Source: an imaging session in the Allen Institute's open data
# Visual cortex compares a moving patch with its background, and running shifts the balance

When a mouse runs forward, the scene at its side slides from front to back. Anything that moves against that stream is probably moving by itself. In the primary visual cortex of the mouse described here, more than half of the neurons were sensitive to this relation between a patch and its background. About as many preferred the two to move together as preferred them to clash, so the average of all cells concealed most of the effect.

The comparison was lopsided in two ways. It worked well against three directions of background motion and poorly against the fourth, the one an animal would see if it went backwards. It also depended on what the mouse was doing. At rest the tissue as a whole favoured conflicting motion. During fast running that preference vanished, as many more cells came to favour uniform motion.

## The tissue and the experiment

A neuron in primary visual cortex is driven from a small part of the visual field, its receptive field, and is modulated by what happens around it. Usually a matching surround suppresses the cell and a differing one suppresses it less.

This session followed 3,846 neurons in a seven-month-old female mouse. They lay in a column 400 µm wide, sampled at eight depths from 45 to 338 µm, which spans the upper layers and probably reaches layer 4 or slightly beyond. A fast calcium indicator, concentrated in cell bodies, labelled excitatory and inhibitory neurons alike, and the two cannot be told apart here. "Activity" below means firing inferred from that calcium signal.

The head-fixed mouse had no task. For 51 minutes she watched 2,024 one-second displays of moving dots on a dark screen, half a second apart. Dots in a central disc moved in one of eight directions, while dots in the background moved in one of four. Other trials showed the disc alone or one uniform field. In nearly all trials, either all the dots or 60% of them moved coherently. I call a difference of 45° or less between disc and background "aligned", and 135° or more "opposed". The names for horizontal directions assume the institute's usual screen placement.

The ordinary properties were in place. Position on the screen mattered to 87% of cells, and 57% were tuned to the direction of uniform dots. Receptive fields clustered on and around the disc, whose influence gave way to the background's about 15° from the screen centre. Cells looking at the middle of the disc responded about 1.5 times as much to the disc alone as to the full field, which is classic surround suppression. The mouse was a keen runner, still for a quarter of the dot period and above 50 cm/s for 38% of it.

## Cells for conflict and cells for agreement

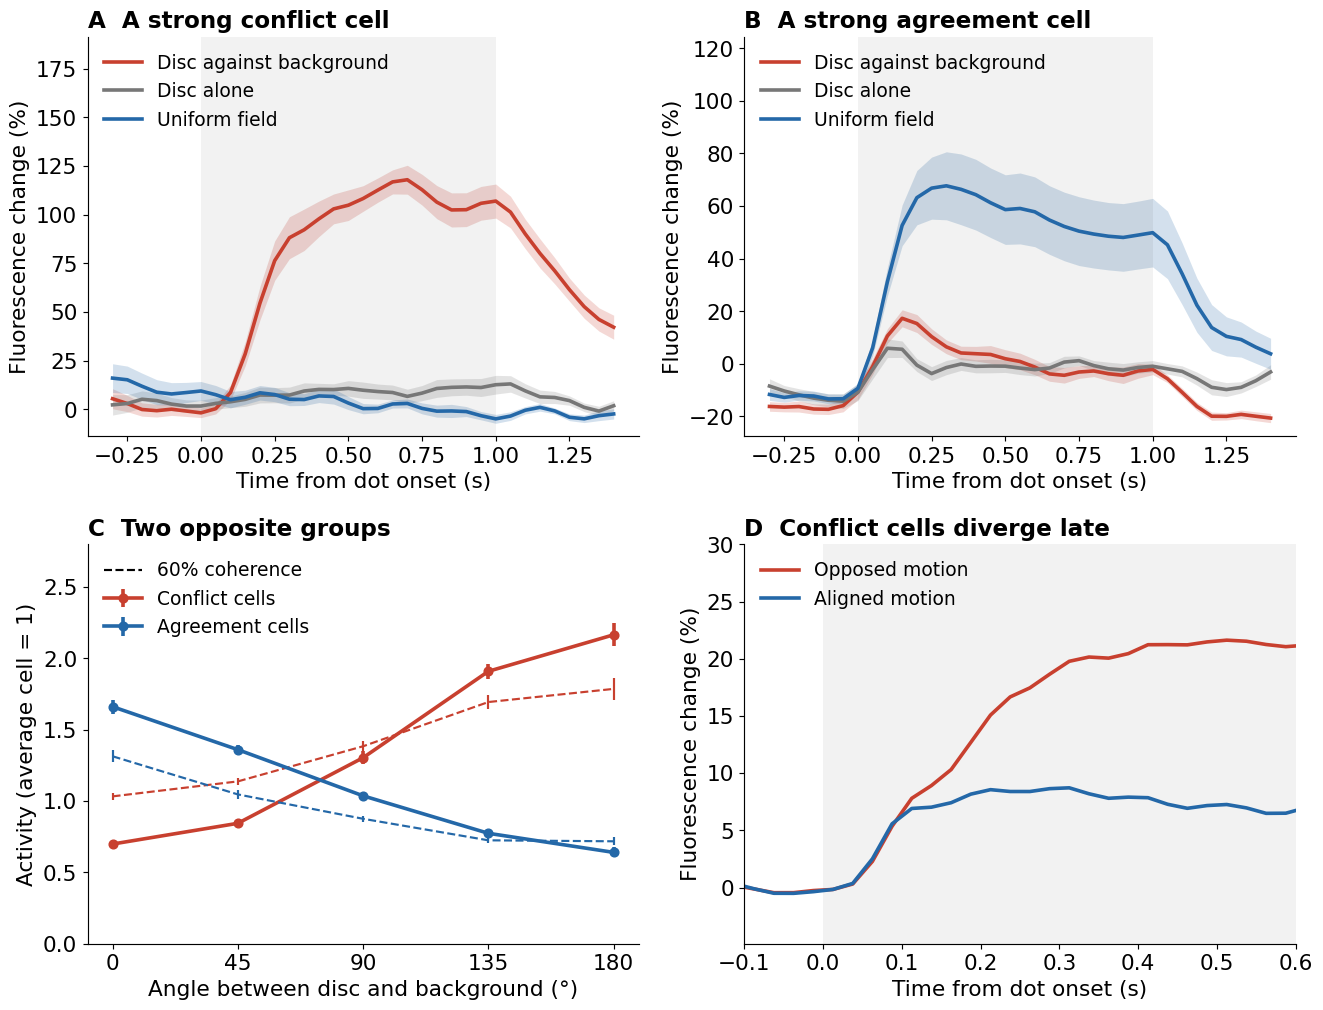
*A and B show two strong examples under the same three stimuli. C shows group averages on trials not used to choose the cells. D shows the first moments of the response in conflict cells. Shaded bands and bars are standard errors.*

**Two opposite preferences nearly cancel.** Beyond any preference for the disc's direction or the background's, 29% of neurons grew more active as the angle between the two widened. I call these conflict cells. Another 27%, the agreement cells, grew less active. From uniform to exactly opposite motion, conflict cells raised their activity 3.1-fold and agreement cells fell to 39% of their starting level. With 60% coherence the changes shrank to 1.7-fold and 55%. Summed over all neurons, opposed motion produced only 10% more activity than aligned motion, or 19% at full coherence.

The two groups are the ends of a continuum, but a cell's place on it was stable. Its preference in the first half of the dot period predicted that in the second with a correlation of 0.91, and shuffled trials yielded no cells of either kind. The preference survived subtraction of the glow from surrounding tissue. Both kinds occurred at every depth. Conflict cells made up 25–30% of each of the upper seven planes and 39% of the deepest.

Both kinds favoured particular pairings of directions. When a cell's best background was reversed, the effect of angle shrank on average to about a tenth. Simply adding a disc input to a background input and applying a firing threshold reproduces about half of the effect in both groups. The rest may come from suppression by matching motion in conflict cells, and by opposing motion in agreement cells.

**Many conflict cells need both parts of the stimulus.** A conflict cell's best combination, measured on separate trials, drove it on average 2.9 times as hard as the same disc alone and 5.6 times as hard as the same background filling the screen. In 73% of conflict cells the combination exceeded the sum of the two. In 252 cells, about 7% of the population, that excess was significant in each of two independent sets of trials. The cell in panel A is nearly silent until both motions appear together.

Over 40% of mapped conflict cells had receptive fields centred outside the disc, however. They may be driven by the background and vetoed by a matching disc, a possibility left open because the background was never shown with an empty centre. The cleaner test is in cells looking at the disc's middle, where merely lifting suppression should bring the response back to that for the disc alone. Their best combination reached nearly twice that level.

The background also changed which direction a cell wanted. In 445 conflict cells that were tuned under two neighbouring backgrounds, turning the background by 90° turned the preferred disc direction by a median of 34°. In 89% of comparisons the preference moved so as to stay away from the background's direction. A fixed direction detector would not turn at all, and a pure detector of relative angle would turn by 90°. These cells lie in between. Eyes following the background would have pulled the preference the other way.

Similar cells are known in the superior colliculus of the midbrain. There, opposite surrounds enhance excitatory neurons, and about 24% of them respond only to combinations, even with visual cortex removed (Barchini et al., 2018, eLife). Cortex could inherit such a signal through the thalamus or build its own.

**The comparison comes after the first response.** Conflict cells first responded to the appearance of dots, reaching half of that response in about 60 ms whatever the directions. Their responses to opposed and aligned motion began to separate at about 120 ms, and the gap reached half its final size at about 210 ms. Agreement cells followed a similar schedule, at about 100 and 200 ms. Plain selectivity for direction began at 70–90 ms, so most of the delay is the time needed to register motion at all. The comparison starts only some 30–45 ms later in conflict cells, near the limit of this recording's precision. That leaves room for a few more synapses, but does not distinguish local circuits from feedback or a midbrain route.

## One background direction is different

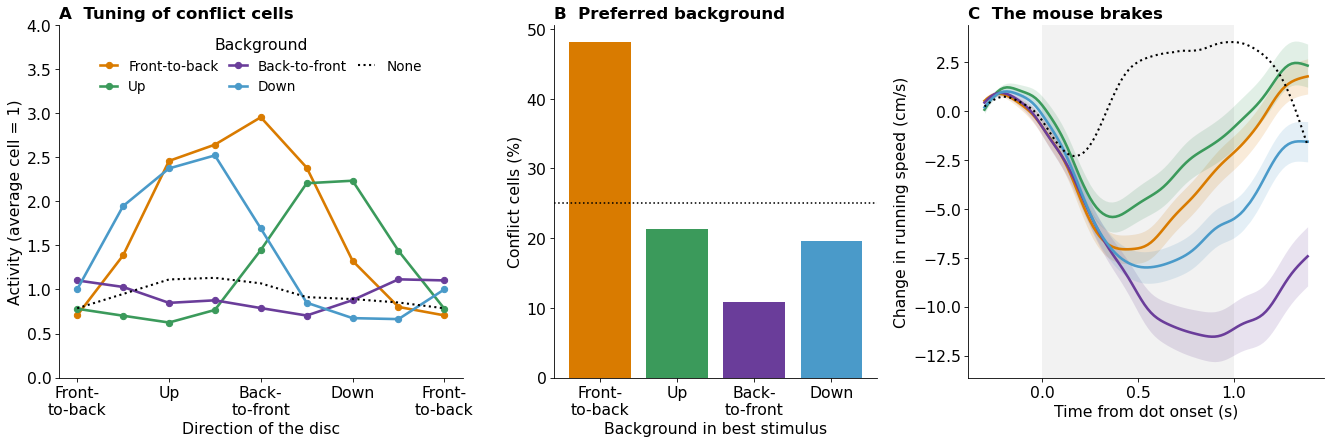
*A shows the mean activity of conflict cells for each disc direction under each background. B shows which background featured in each cell's best stimulus, with the dotted line marking equal shares. C shows running speed, with the colours of A. Dotted curves in A and C show the disc alone.*

**Conflict signals are weak against back-to-front flow.** For 48% of conflict cells the best stimulus had a front-to-back background, the flow produced by running forward. Upward and downward backgrounds took 21% and 20%, and back-to-front took 11%. A disc moving forward against a front-to-back background drove the group 2.7 times as hard as the mirror-image display, although both contain the same two motions and the same border.

The pattern is as much a gap as a peak. Taking each background separately, between 599 and 763 neurons clearly preferred opposed to aligned motion under three of them. Only 296 did so under back-to-front flow. The asymmetry was present both at rest and during running. It held, with the same sign, for cells whose receptive fields lay inside the disc and well outside it, which hints at a shared signal about the whole pattern. It was not universal: in the plane at 215 µm, 48% of conflict cells favoured the display with front-to-back background over its mirror image, against 67–86% in the other planes.

The rest of the tissue leaned the same way, with 42% of agreement cells and 36% of the remaining cells responding best under a front-to-back background. Other work has found a strong front-to-back bias in VIP interneurons, which release excitatory cells from inhibition, and a weaker one in upper-layer excitatory cells, both for faint gratings (Millman et al., 2020, eLife). My guess is that the circuit devotes extra cells to the background flow that an animal usually generates, and to departures from it.

**The mouse braked hardest for that same neglected direction.** Although the dots had no consequences, they altered her running. From a mean speed near 60 cm/s, a back-to-front background slowed her by 10.8 cm/s within about a second. Front-to-back flow slowed her by 3.4, upward by 1.8 and downward by 6.1 cm/s. Braking for back-to-front flow did not wane over the session. It grew from 7.6 to 13.9 cm/s as coherence rose from 60% to 100%, and braking for the other directions grew too. The disc alone caused only a brief dip, and its direction made no difference.

Speeds under the two horizontal backgrounds separated at about 550 ms. The cortical asymmetry was fully present by 300 ms, so braking did not create it. Early activity in either cell group said little about how hard she braked on a given trial, with correlations below 0.2, much as for other cells. A reflex that steadied the scene would have sped her up to keep pace with back-to-front flow. The braking may instead be a reaction to unusual motion or an attempt to turn, and it may well be controlled outside this patch of cortex.

## Running changes what the population favours

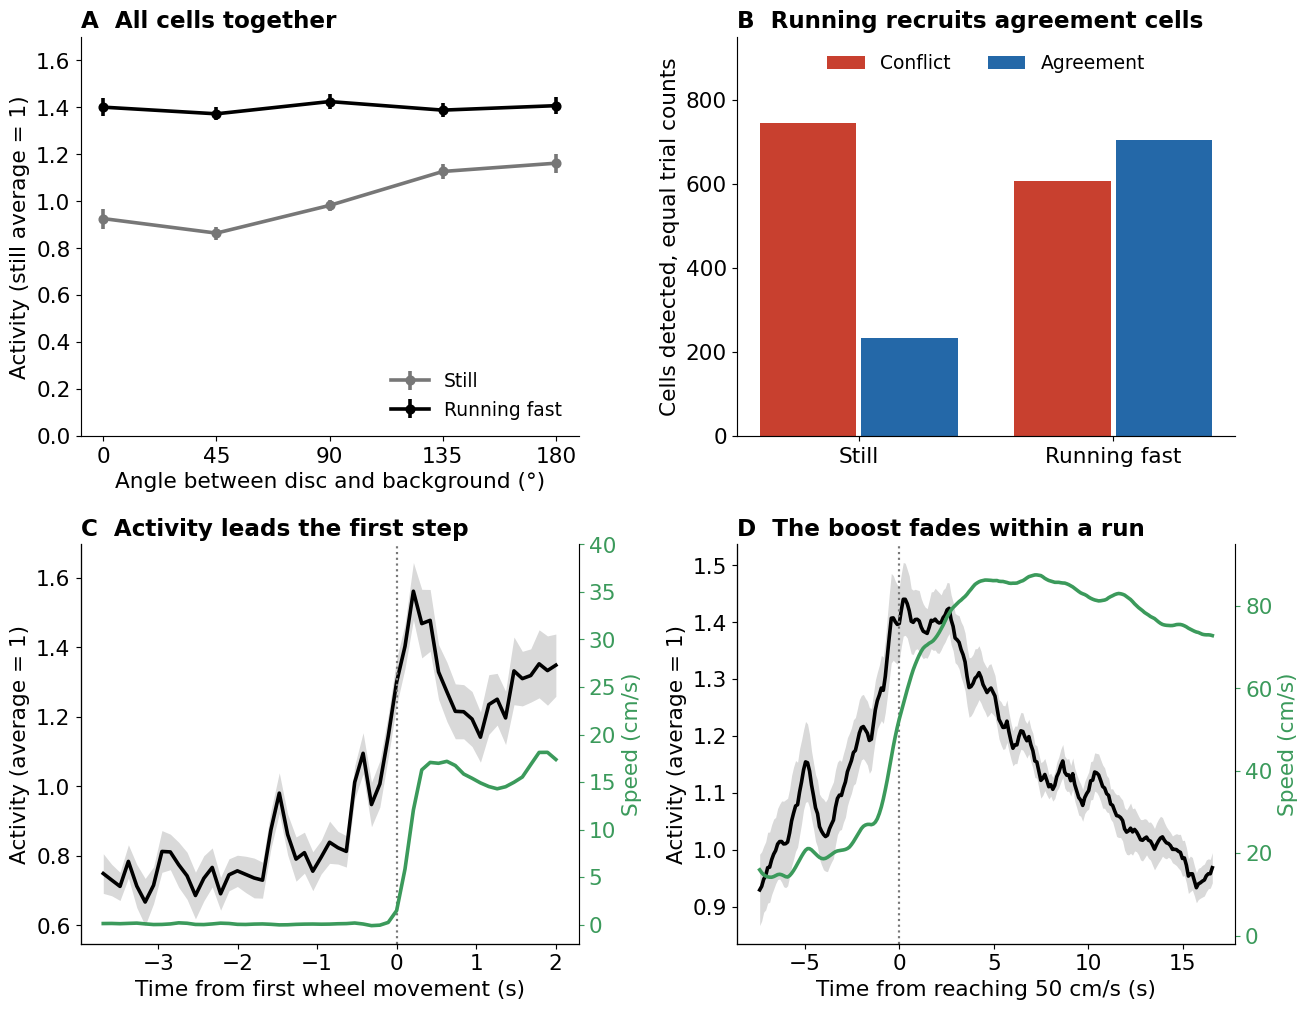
*A shows the activity of all cells at rest and above 50 cm/s. B counts the cells of each kind detectable in each state. C and D show population activity in black, with the average response to the dots removed, and running speed in green.*

**Running recruits the agreement cells.** In the still mouse, opposed motion produced 29% more total activity than aligned motion (95% interval 21–37%). During fast running the advantage was 1% (−4 to 6%). Running raised activity under aligned motion by 55%, but under opposed motion by only 23%.

The two groups gained unequally. Agreement cells responded 1.9 times as strongly to aligned motion during running as at rest, while conflict cells responded 1.2 times as strongly to opposed motion. With equal numbers of trials, 744 conflict cells and 233 agreement cells were detectable at rest. During running there were about 610 and 700. The gain came from the newcomers, since agreement cells already evident at rest responded no more strongly during running. Conflict cells kept signalling, but they no longer dominated the total.

The shift appeared in every plane and in both halves of the session. Gaze is a real rival, because the disc's footprint on the cortical map moved by about 8° between rest and running, as it would if the eye had turned. After allowing for that, the shift remained in cells looking near or beyond the disc's edge. For those more than 20° from its centre, a 38% advantage for opposed motion disappeared. Cells looking at the middle of the disc had little net preference in either state.

One might expect a running animal's cortex to discount the flow that running normally causes. Here running amplified the response to aligned front-to-back flow by about 60%, just as for upward and downward flow. Only back-to-front flow gained less, roughly 37%. The dots were not coupled to the wheel, however, so they were never a true consequence of her steps.

Running is known to increase the responses of somatostatin interneurons to large stimuli (Dipoppa et al., 2018, Neuron), and some agreement cells may be of that type. At 27% of all neurons, though, they are too numerous to be only interneurons. A selective boost to excitatory cells that pool motion over wide areas seems more likely. Running and arousal cannot be separated in this recording.

**The boost starts before the first step and fades during the run.** Across 42 starts from rest, population activity was already raised 0.2–0.5 s before the wheel clearly turned, by 27% of its average level. It rose in 33 of those starts. An arousal or motor signal probably reaches cortex ahead of the stride, although small preparatory movements could contribute.

Activity then peaked as she accelerated. In all 26 long, fast runs it declined between about the third and the fourteenth second, by 28% on average, while speed slipped only from 80 to 76 cm/s. By then the two deepest planes were back at their resting level, and the upper six remained 24–63% above theirs. The same speed thus went with quite different cortical states, depending on how long she had been running.

Some of this fade may be optical. Changes in blood vessels can alter two-photon signals substantially (Yogesh et al., 2025, eLife), and the tissue here dimmed by about 4–7% over the same interval. That could explain roughly half of the accompanying 20% fall in large calcium transients. Dimming does not readily explain why conflict cells faded by 36% while the agreement cells mixed among them faded by 18%. The neural part may reflect a surge of neuromodulators at the start of a run, followed by adaptation.

## Sparse responses in interleaved groups

**Cells of the same kind fluctuate together, even without dots.** The median neuron produced about three large calcium transients a minute, counting rises of more than five times its noise. Such a transient typically raised fluorescence by 140% and fell by half in about a quarter of a second. These are probably bursts, and isolated spikes would often be missed. About 9% of cells produced one on any given trial. Even for its best stimulus, the median conflict cell did so on only 18% of repeats. The population was nonetheless reliable: its pattern on a single fully coherent trial distinguished a 135° from a 45° difference 97% of the time.

Trial-to-trial fluctuations, beyond those due to stimulus and running, were weakly shared and followed the groups. Correlations averaged 0.028 between conflict cells, 0.021 between agreement cells and 0.007 across the two kinds. Cells of the same kind also correlated more during two minutes of grey screen, spent running, before any dots had appeared that day, at 0.007 and 0.008 against 0.003. A set of 276 cells that strongly preferred conflict against front-to-back flow correlated at 0.021 on that grey screen, five times the population average.

The groups had no territory of their own. Among cells of these two kinds, neighbours within 25 µm matched 49% of the time and distant pairs 50%. The likely arrangement is a set of interleaved networks, each sharing inputs or connections, though correlations alone cannot show wiring.

## What this means, and how far it goes

This one session shows a patch of primary visual cortex carrying a strong, often more-than-additive signal for relative motion, alongside an opposite signal for uniform motion. Both are biased by the direction of background flow, and the second depends heavily on running. The directional bias could be specific to this part of the visual field, this dot speed or this animal.

It does not show that the mouse saw the disc as an object. Mice in other experiments were poor at locating figures defined only by opposing motion (Luongo et al., 2023, eLife), and this mouse's running depended on the background's direction. Conflict cells may flag that something is moving against the flow without outlining its shape. That is a guess, but it makes a prediction: mice should detect a patch moving against front-to-back flow more easily than its mirror image.

